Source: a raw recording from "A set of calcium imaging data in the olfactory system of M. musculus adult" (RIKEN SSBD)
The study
The authors use in vivo two-photon GCaMP imaging in adult mice at several levels of the olfactory system (sensory neuron cell bodies, their axon terminals in glomeruli, and mitral/tufted cells) to compare activity during nasal airflow and during odors at several dilutions.

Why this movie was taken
It is one odor trial of that collection, in a living, tracheotomized mouse with artificial sniffing (one cycle per 0.6 s, inferred). GCaMP3 (brighter when calcium rises) is in mitral/tufted cells of the olfactory bulb; that these are dendrites in glomeruli is inferred. Odor: acetophenone 1:100 (inferred from the file label), for 12 s. Stimulus times are not recorded; onset at about 55 s is an inference, so offset would be near 67 s. Both panels show the same 465 x 24 µm strip. Top: gray fluorescence. Bottom: dF/F against the mean of 48-53 s, blurred; black no change, red to yellow to white increase, blue to cyan decrease. 259 frames, 0.108 s apart, each the mean of 3 scans, cover 48.0-75.9 s of an 81 s recording. No motion or bleaching correction; detector offset not subtracted.

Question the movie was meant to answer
Does mitral/tufted cell calcium change around the odor exposure, and if so where along the strip, in which direction, when, and with any relation to the sniff cycle?

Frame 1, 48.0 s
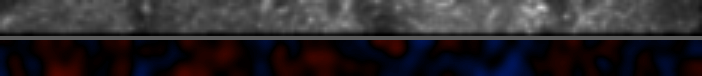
Mitral and tufted cells, the output neurons of the olfactory bulb, are at their pre-odor baseline here. Each typically sends one apical dendrite into a single glomerulus, where axons of sensory neurons sharing one receptor type release glutamate onto its tuft. Depolarization and spiking admit calcium, which GCaMP3 reports on a scale of hundreds of milliseconds, while periglomerular and granule cells inhibit and can push activity below rest. Because the mouse is tracheotomized, nasal airflow is set by the artificial sniff rather than by breathing, and in other work airflow alone can drive the bulb rhythmically. The trial asks which stretches of this strip acetophenone excites or suppresses, and whether they follow the sniff.

GCaMP3 fluorescence forms a fine, mottled texture along the strip, as expected of packed dendrites, with brighter stretches separated by a few dim gaps. These may be neighbouring glomeruli with borders or vessels between them, but brightness also depends on expression and depth, so it does not rank activity. The dF/F shows only weak, scattered rises and dips with no coherent active domain. Since this frame falls within the reference period, they probably reflect noise, slight motion or sniff-locked and spontaneous activity, which one frame cannot separate.

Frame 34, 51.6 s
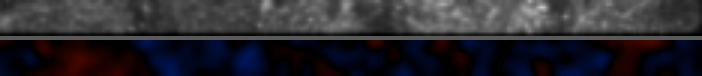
In the brightest broad stretch, mitral and tufted dendrites already follow the sniff before any odor. Their GCaMP3 rises about 5% above reference at 48.4, 49.0, 49.5, 50.2, 50.8 and 51.4 s and falls about 5% below it in between, a steady period near 0.6 s; at 51.6 s they are just past a peak. In other work, air intake alone activates mechanoreceptors in sensory neurons, and mitral and tufted cells burst and are then inhibited in each breath without odor (PMC5179112). Airflow-driven input probably does the same here. Lateral tissue shifts are well under a micrometre and repeat at a slightly different rate, so motion explains these pulses poorly.

No other stretch shows this rhythm clearly. The end stretch before the first dim gap dips about 5% at 49.2-49.6 s, rises about 6% across most of its length at 51.1 s and is patchy at 51.6 s. Such irregular, reversible swings could be spontaneous network activity or changing sensory drive. Neither pattern is sustained, and together they set the size a real acetophenone response must exceed.

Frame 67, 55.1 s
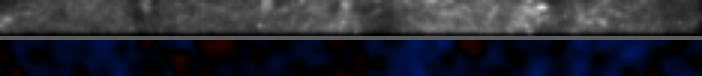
The mitral and tufted cells have not begun a recognizable odor response: no stretch of dendrite shows growing or sustained excitation by 55.1 s. The brightest broad stretch keeps its sniff rhythm, with peaks 4-7% above reference at about 52.0, 52.6, 53.2, 53.7 and 54.4 s and a weak one near 55.0 s, so the nose is still passing airflow without a new stimulus reaching these cells.

The end stretch before the first gap makes the largest spontaneous move so far: GCaMP3 jumps to about 12% above reference at 53.0 s and fades over about 0.5 s, probably a brief shared burst, since it fills the stretch and does not repeat on the next sniffs. Beyond the last gap, calcium is patchily raised at 53.4 s, falls up to 8% below reference at 54.5 s and partly recovers by 55.1 s. Inhibition from periglomerular or granule cells could lower calcium there, but this dip precedes the inferred onset and reverses, so spontaneous activity or changing airflow drive is at least as likely. If onset is near 55 s, odor delivery, receptor transduction and GCaMP3 kinetics would still delay any visible rise.

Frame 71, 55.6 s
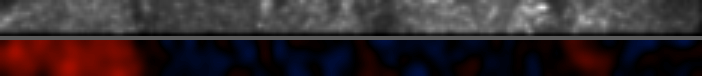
Mitral and tufted dendrites in the end stretch before the first dim gap are suddenly excited together. Their GCaMP3 signal is near reference, with only weak, patchy rises, until 55.5 s, then climbs about 14% across the whole stretch by 55.6 s, already slightly above its largest pre-odor burst. The rise stops at the dim gap and the neighbouring stretch stays near or below reference, as expected if this is one glomerulus, whose dendrites share sensory input and are coupled to each other. Focus drift would less readily respect that border. The timing fits the first odor-laden sniff after the inferred onset, but an airflow-driven or spontaneous burst remains possible until the rise persists or repeats.

Beyond the last gap, GCaMP3 rises broadly at 55.5 s but shrinks to a patch by 55.6 s, so a response there is unproven. The brightest broad stretch, due another airflow pulse near 55.5 s, only returns from its dip to reference, giving no sign of sustained inhibition.

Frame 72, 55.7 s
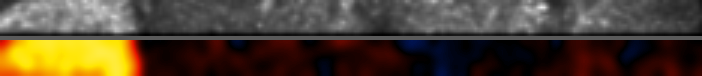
The mitral and tufted dendrites of the end stretch are now firing into a strong, shared calcium rise. Within about a tenth of a second, GCaMP3 climbs from about 14% to about 80% above reference, far beyond any earlier baseline swing, and the raw fluorescence brightens too. The whole stretch rises almost evenly and stops sharply at the first dim gap, which strengthens the reading of one glomerulus. Near-synchronous glutamate release from its sensory axons probably depolarizes all the tufts together, with dendritic coupling and glutamate spillover helping to recruit them. Calcium entry through NMDA receptors and voltage-gated channels would then drive the steep rise.

This size makes focus drift or an ordinary airflow-driven burst less likely, and an acetophenone response more likely. The other stretches show only weak rises and dips within their baseline range. Beyond the last gap the patch beside the gap persists weakly, so neither excitation nor lateral inhibition is established there.

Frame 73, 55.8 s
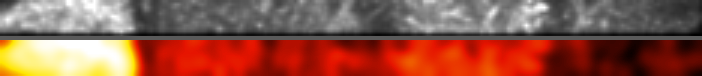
Excitation is no longer confined to the end glomerulus: within about a tenth of a second, mitral and tufted dendrites across the two middle stretches also gain calcium. GCaMP3 rises from near reference to about 25% above it in the adjacent stretch and about 34% in the brightest broad stretch, where raw fluorescence brightens too. Beyond the last gap it reaches only about 10%, patchily, but this is at or beyond the top of its baseline range, so a weak excitation may be starting there as well. The end stretch climbs further, so its drive has not yet been cut off by inhibition.

The lag of about 0.1 s and the smaller size would fit sensory neurons whose receptors bind acetophenone less well, and so reach threshold later as odor builds up in the nose. Excitation relayed between glomeruli is another possibility. Scattered light from the end stretch is a poor explanation, because the farther middle stretch rises more than the adjacent one. Tissue position does not jump at this moment, but nearly simultaneous brightening could still include an airflow-driven burst, so persistence matters.

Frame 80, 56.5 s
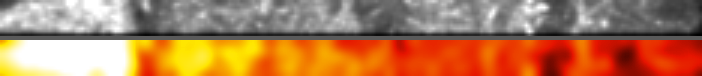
The glomerular stretches now pulse at different phases of the sniff. In the end glomerulus, mitral and tufted calcium peaks at 55.9 s, sags at 56.1 s and peaks again at 56.4 s, about 0.55 s later, as a second odor-laden sniff would produce, with GCaMP3 decaying too slowly to return to baseline between them. Two pulses do not yet prove sniff-locking.

The adjacent middle stretch reaches its first peak at 56.1 s, about 0.2 s after the end glomerulus, falls by about a quarter until 56.4 s and turns up again by 56.5 s, so its own second pulse is starting late. The brightest broad stretch also peaks near 56.05 s, at about 80%, then halves by 56.4 s and pauses; that peak comes when its next airflow pulse would have been due, so odor drive may be riding on its usual late sniff phase. Its fall suggests brief drive or curtailment by periglomerular or granule cell inhibition. Beyond the last gap, a small pulse at about 56.0 s is followed by a larger one at 56.5 s, nearly in step with the end glomerulus, so that response is early but weak and growing. These region-specific changes weaken a focus shift as the common cause.

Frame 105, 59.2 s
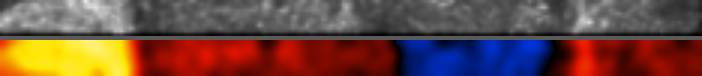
Odor-evoked activity now splits into sustained pulsing, adaptation and suppression. In the brightest broad stretch, mitral and tufted calcium pauses at 56.5 s, falls through reference by 57.4 s and settles about 14% below it by 59.2 s, with hardly any pulse. Sharp borders and raised neighbours argue against focus drift. Periglomerular and granule cells, recruited by the excited glomeruli, could suppress its ongoing activity; but strong lateral inhibition was scarce in optogenetic mapping of the bulb (PMC6367436), so loss of its airflow-driven input or post-burst hyperpolarization is a real alternative.

The end glomerulus remains strongly excited in separate volleys, peaking near 57.0, 57.6, 58.2 and 58.8 s, while the troughs sink from about 110% to 73% above reference. The adjacent middle stretch pulses too, about 0.3 s after each volley, and its peaks shrink from about 84% to 24%, consistent with receptor adaptation, transmitter depression or growing inhibition.

Beyond the last gap, excitation grows over successive sniffs, reaching about 60% beside the gap at 57.7 s, then keeps pulsing; 59.2 s falls in a trough. This build-up fits sensory neurons that need more odor, or more sniffs, to reach their full drive.

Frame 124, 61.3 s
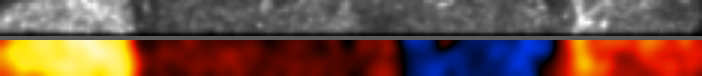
Mitral and tufted calcium pulses in glomeruli at both ends of the strip, most likely as each sniff delivers a volley of odor-driven glutamate. The end glomerulus peaks at about 59.4, 60.0, 60.6 and 61.2 s, and the stretch beyond the last gap follows each peak by less than 0.1 s. The end glomerulus stays strongly raised even between pulses, about 60-67% above reference, because the next volley arrives before GCaMP3 has decayed.

The adjacent middle stretch is weakly excited in the opposite half of the cycle, with maxima near 59.7, 60.3 and 61.0 s, about 0.3 s after each volley. That is the delay it had at its first odor peak, so late sensory drive is a simple explanation; inhibition recruited by the end glomeruli could also shift its phase. Lateral tissue shifts follow a different rhythm, so motion does not explain it.

The far middle stretch stays about 12% below reference, and the sniff pulses it made before odor, about 5% either way, have shrunk to around 1%. Its dendrites have therefore lost most of their airflow response as well as their mean activity, which suggests removed sensory drive or inhibition strong enough to block it.

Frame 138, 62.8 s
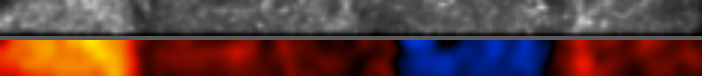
Sniff-paced excitation continues with little loss of drive. In the first-excited end glomerulus, mitral and tufted calcium peaks at 61.8 and 62.4 s, both about 100% above reference and close to the peak at 61.2 s, with troughs near 61.5, 62.1 and 62.8 s. The steady 0.6 s spacing is what renewed glutamate release at each sniff predicts, with GCaMP3 only half decayed between volleys. Beyond the last gap, pulses near 61.9 and 62.5 s keep the height they had at 61.3 s, and the weak rise at 62.8 s is simply a trough. Receptor adaptation, transmitter depression or growing inhibition may be acting, but over these two or three sniffs it costs only a few percent.

The adjacent middle stretch repeats its opposite phase, with maxima near 61.4, 62.1 and 62.7 s, a constant 0.3 s after the volleys. Such a fixed lag fits delayed input or inhibition timed by each sniff; tissue shifts keep a different rhythm. The far middle stretch remains suppressed, with only about 1% modulation.

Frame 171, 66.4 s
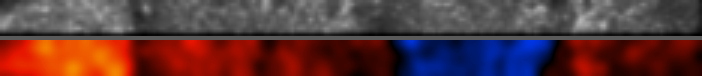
Six more sniff volleys reach the first-excited end glomerulus before the inferred odor offset near 67 s, and they wane only slowly. Its mitral and tufted calcium peaks near 63.0, 63.6, 64.2, 64.8, 65.4 and 66.0 s, from about 98% above reference down to 83%, while the troughs fall from about 53% to 43%; 66.4 s is one of those troughs. Loss of about 15% over 3 s fits partial adaptation. In anesthetized mice, habituation after a longer, 30 s exposure was mainly peripheral, in the sensory neurons (PMC4585128), but transmitter depression and inhibition are not excluded here.

The stretch beyond the last gap pulses with it, from about 43% to 38% beside the gap. The adjacent middle stretch stays weakly excited, with maxima near 63.3, 63.9, 64.5, 65.1, 65.7 and 66.3 s, about 0.3 s after every volley, so its phase shift is fixed.

The far middle stretch remains about 12% below reference, 9 s after crossing it, with its pulses still under 2%. Since suppression does not relax as the end glomerulus weakens, that glomerulus's output alone probably does not set it.

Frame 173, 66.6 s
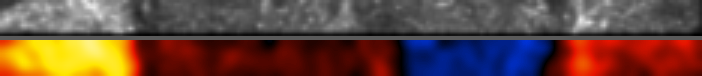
Sensory drive to the first-excited end glomerulus is still strong just before the inferred odor offset. Within about 0.2 s, its mitral and tufted calcium climbs from a trough about 43% above reference to 83%, the same height as the volley before, and raw fluorescence brightens too. An oblique band near the first gap leads at 66.5 s, and most of the stretch follows by 66.6 s. This is a fresh sniff's volley of glutamate, most likely: it arrives 0.6 s after the last.

Beyond the last gap, GCaMP3 rises over the same interval, most beside the gap, which supports shared sniff timing. The adjacent middle stretch slips from about 18% to 11% as the ends rise, repeating its opposite phase; delayed input or rhythmic inhibition could explain it. The far middle stretch stays suppressed with almost no change, so its suppression does not visibly follow this pulse.

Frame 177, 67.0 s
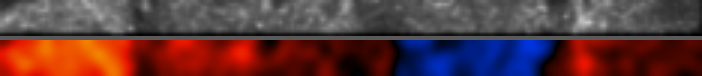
The first-excited end glomerulus completes one sniff pulse: its mitral and tufted dendrites peak at 66.6 s, lose much of that rise by 66.9 s and then change little. Sensory glutamate release probably ends with each sniff and inhibition may help stop firing, so calcium is cleared, while slow GCaMP3 decay or residual firing keeps the signal about 44% above reference. Beyond the last gap, calcium peaks about 0.1 s later at most and falls to a weak rise by 67.0 s, except beside the gap. Although odor offset is inferred near 67 s, this looks like an ordinary trough; a missing pulse near 67.2 s would be better evidence.

The adjacent middle stretch does not act as one unit: the half nearer the end glomerulus gains calcium from 66.8 s, to about 20%, while the half nearer the suppressed stretch stays near 10%. It may therefore hold more than one glomerulus, with the nearer one carrying most of the opposite-phase rhythm. Suppression in the far middle stretch persists, with only a 2-3% residual pulse near 66.8 s.

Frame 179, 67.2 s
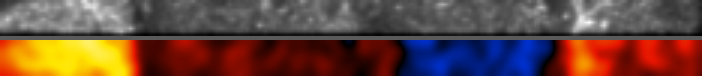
The first-excited end glomerulus receives another sniff's volley, so odor drive has not visibly ended. Its mitral and tufted calcium jumps from the trough within about 0.1 s, then gains only a little more by 67.2 s, reaching about 77% above reference. This is the pulse expected near 67.2 s, about 0.6 s after the last. Odor offset therefore either comes slightly later than inferred or has not yet reached the dendrites, because odor lingering in the nose and delays in receptor transduction could carry one more volley. Airflow alone is a weaker explanation, since no pre-odor swing was this large.

Beyond the last gap, calcium rises with it but is still climbing at 67.2 s, strongest beside the gap, so slower or weaker input there remains plausible. In the adjacent middle stretch, the half nearer the end glomerulus falls as that glomerulus rises, while the other half barely changes. This repeats the opposite phase and supports more than one glomerulus there, with delayed input or rhythmic inhibition as possible causes. The far middle stretch stays suppressed without following the pulse.

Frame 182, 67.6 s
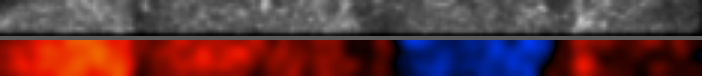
The sniff volley that began near 67.1-67.2 s now runs down. Mitral and tufted calcium in the first-excited end glomerulus stays high until 67.3 s, then drops from 67% to 37% above reference by 67.6 s, with raw fluorescence dimming too, as expected when sensory glutamate release pauses and calcium is cleared faster than it enters. Beyond the last gap, calcium gains nothing after 67.2 s and falls nearly to reference by 67.6 s, except beside the gap, so the slower input suggested there gains no support. Both declines are on time for an ordinary trough, though the end glomerulus is already slightly below its last ones; odor removal would show as a missing or smaller pulse near 67.8 s.

As the end glomerulus falls, the nearer half of the adjacent middle stretch gains calcium through 67.6 s, while the other half changes only weakly. This opposite phase fits delayed input or release from rhythmic inhibition. The far middle stretch stays suppressed, so its inhibition or lost drive outlasts individual sniffs.

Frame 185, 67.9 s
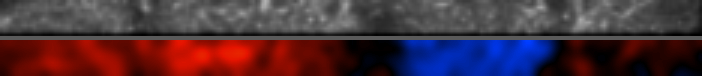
The odor-driven volleys to the first-excited end glomerulus have probably stopped. A new pulse was due near 67.8 s, but its mitral and tufted calcium keeps falling, from about 37% to 16% above reference by 67.9 s, well below the troughs of the preceding sniffs. Without renewed glutamate from sensory axons, the dendrites clear calcium and GCaMP3 decays. This fits the inferred offset near 67 s plus brief clearance of odor from the nose, although a late or weak volley is not yet excluded. Beyond the last gap, calcium also fails to rebound and sinks to patches near reference.

The nearer half of the adjacent middle stretch rises to about 24% and holds there, now exceeding the end glomerulus and above its recent maxima. Release from inhibition tied to the missing volley could lift it, but its usual late pulse and a rebound after odor would look similar. The far middle stretch sinks a little further, from about 12% to 16% below reference. It does not recover as the volley goes missing; odor may have been supplying some excitation against its suppression, or scattered light from its neighbours may have masked part of it.

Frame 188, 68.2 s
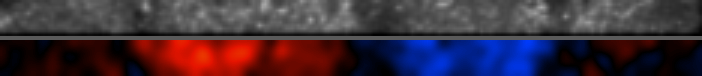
Odor-driven excitation of the first-excited end glomerulus has now all but ended. Its mitral and tufted calcium drops fastest between 67.9 and 68.0 s, then drifts to patches near reference by 68.2 s, so the volley due near 67.7-67.8 s was missing rather than late. With no new glutamate from sensory axons, calcium clearance and GCaMP3 decay return the dendrites to rest within about 0.8 s of their last plateau. Beyond the last gap, calcium also settles into weak patches above and below reference, consistent with odor removal ending both responses.

The adjacent middle stretch stays raised, most in the half nearer the end glomerulus, so light scattered from that glomerulus cannot explain its signal. Relief from inhibition, slower input or a rebound after odor could sustain it. The far middle stretch remains suppressed although the end glomerulus is nearly silent; slow inhibition, prolonged hyperpolarization or slow recovery of its ongoing drive would fit. Bleaching alone would not spare its neighbours.

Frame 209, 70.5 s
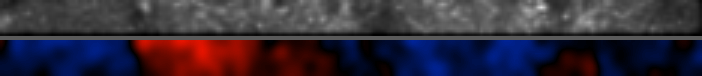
The end glomeruli have moved from odor-driven excitation to a shallow after-response. In the first-excited one, mitral and tufted calcium slips below reference by 68.7 s and then lies flat, 5-8% below it, to 70.5 s, with no pulses and little of the irregular fluctuation it showed before odor; beyond the last gap, calcium also becomes mostly slightly low. Lingering inhibition, hyperpolarization after firing, or sensory neurons still adapted to odor could silence ongoing activity. The lost fluctuation fits silencing better than bleaching or slow focus drift, which would lower the signal without removing bursts.

The adjacent middle stretch remains excited, about 16% above reference at 68.8-69.2 s and 22% at 69.3 s, mostly in its nearer half, with only a weak rhythm. In the far middle stretch, suppression eases gradually but incompletely, from about 16% to 9% below reference. Small beats return near 69.9 and 70.5 s, about one sniff apart, so airflow-driven input is probably beginning to reach these dendrites again before their mean activity has recovered.

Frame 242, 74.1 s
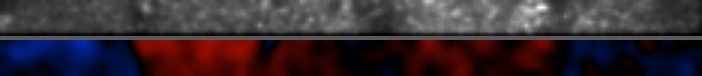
Mitral and tufted dendrites in the far middle stretch now come out of suppression, about 6 s after the inferred odor offset, and their sniff rhythm returns with them. GCaMP3 peaks near 71.2, 71.7, 72.3, 72.9, 73.5 and 74.1 s, one sniff apart, each peak generally higher than the last: from about 6% below reference to 10% above. The troughs recover too, so the mean crosses reference near 73 s, with raw fluorescence brightening. Bleaching cannot produce this recovery, and tissue shifts run at a different rate. Because the pulses grow as the baseline climbs, returning airflow-driven sensory input, slow loss of periglomerular or granule cell inhibition, or both probably restore activity. The small overshoot could be rebound, but is only slightly above the pre-odor peaks.

The first-excited end glomerulus stays flat and 5-8% below reference, without its pre-odor bursts, so its after-response has not cleared. Beyond the last gap, calcium only fluctuates around or slightly below reference. The adjacent middle stretch remains excited, most in its nearer half, easing from about 18% to 12%, consistent with slow input or lasting depolarization.

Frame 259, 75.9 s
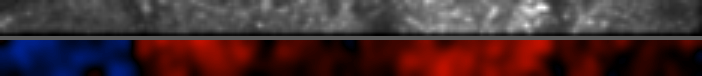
Activity in the far middle stretch is back and locked to the sniff. GCaMP3 in its mitral and tufted dendrites peaks near 74.1, 74.7, 75.3 and 75.9 s, 10-16% above reference, and falls to about 3-6% in between. Pulse size and timing match those before odor, about 5% either way and at the same point of the extrapolated 0.6 s cycle, now on a mean raised by about 9%. Airflow-driven sensory input regaining control as inhibition fades would fit. Cyclic tissue motion is a poor explanation: lateral shifts are under about half a micrometre, repeat every 0.54 s rather than 0.6 s, and continued through odor while these pulses nearly vanished.

The first-excited end glomerulus stays shallowly suppressed, about 7% below reference and without clear pulses or bursts, so its after-response outlasts the inferred offset by about 9 s; silenced ongoing activity explains the lost bursts better than bleaching or drift. The nearer half of the adjacent middle stretch remains excited at both phases, about 9-16%, supporting a real, lasting rise. Beyond the last gap, calcium edges from slightly low to patchily above reference, within its pre-odor range.

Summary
Mitral and tufted cells receive glutamate from sensory axons in glomeruli, while periglomerular and granule cells inhibit them. GCaMP3 reports the resulting dendritic calcium. Before odor, the far middle stretch already pulsed about 5% either way every 0.6 s, probably from airflow; the other stretches made only irregular swings, the largest a 12% burst in the first end stretch at 53.0 s. That end stretch, probably one glomerulus, brightened sharply at 55.6-55.8 s. Both middle stretches joined within about 0.1 s, and the stretch beyond the last gap rose weakly from 55.8 s and grew over four sniffs. The far middle stretch reversed, fell below reference from 57.4 s and lost most of its sniff pulses, through inhibition or lost drive. Both end stretches pulsed nearly together every 0.6 s, as expected if each sniff renews glutamate release, while the adjacent middle stretch pulsed about 0.3 s later. The last volley peaked at 67.2 s and the one due near 67.8 s was missing. The first end stretch neared reference by 68.2 s, then lay 5-8% below it from 68.7 s. The far middle stretch regained its pulses from about 70 s and its mean crossed reference near 73 s, while the adjacent middle stretch stayed raised to 75.9 s.

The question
The movie answers this largely. Calcium clearly changes around the inferred odor period, and differently by stretch: strong excitation in the first end stretch, weaker excitation in the adjacent middle and far end stretches, and brief excitation then suppression in the far middle stretch (55.8 versus 66.4 s). A relation to a 0.6 s rhythm is strong: about twenty evenly spaced volleys in the first end stretch, matched within about 0.1 s beyond the last gap, about 0.3 s later in the adjacent middle stretch, and present before and after odor, but nearly absent during it, in the far middle stretch. Lateral tissue motion has a different rhythm, so it does not explain these pulses. Three repeat trials of the same strip show the same directions, order and rhythm. Stimulus times and sniff period are still inferred, no sniff trace is shown, and none of these trials is a blank, so odor causation is very likely but not proven.

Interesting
First, odor replaces the far middle stretch's airflow rhythm with suppression. It swings from excitation to suppression within about 2 s, sinks slightly further when the volleys stop, and regains its old pulse size and phase as it recovers. Slow inhibition or lost ongoing sensory drive could explain this; I am confident of the sequence, not the cause. Imaging sensory terminals there, or blocking GABA receptors locally, would separate these.

Second, the half of the adjacent middle stretch nearer the first end glomerulus pulses about 0.3 s after it on nearly every sniff and remains raised more than 8 s after that glomerulus's last volley. The lag is close to the sniff phase of the far middle stretch's airflow pulses, so late sensory input is plausible, with sniff-timed inhibition as the alternative. I am confident of the lag and the lasting rise. Changing the sniff rate would test it: a fixed delay should stay near 0.3 s, a fixed phase should not.

Third, the first end glomerulus lies slightly below reference from 68.7 to 75.9 s and loses its spontaneous bursts, in this trial and its repeats. Hyperpolarization, lingering inhibition or receptor adaptation could silence it. I am moderately confident, because bleaching or drift could add to the dip but would not by themselves remove the bursts. Longer recordings, blank trials and varied odor durations would test it.

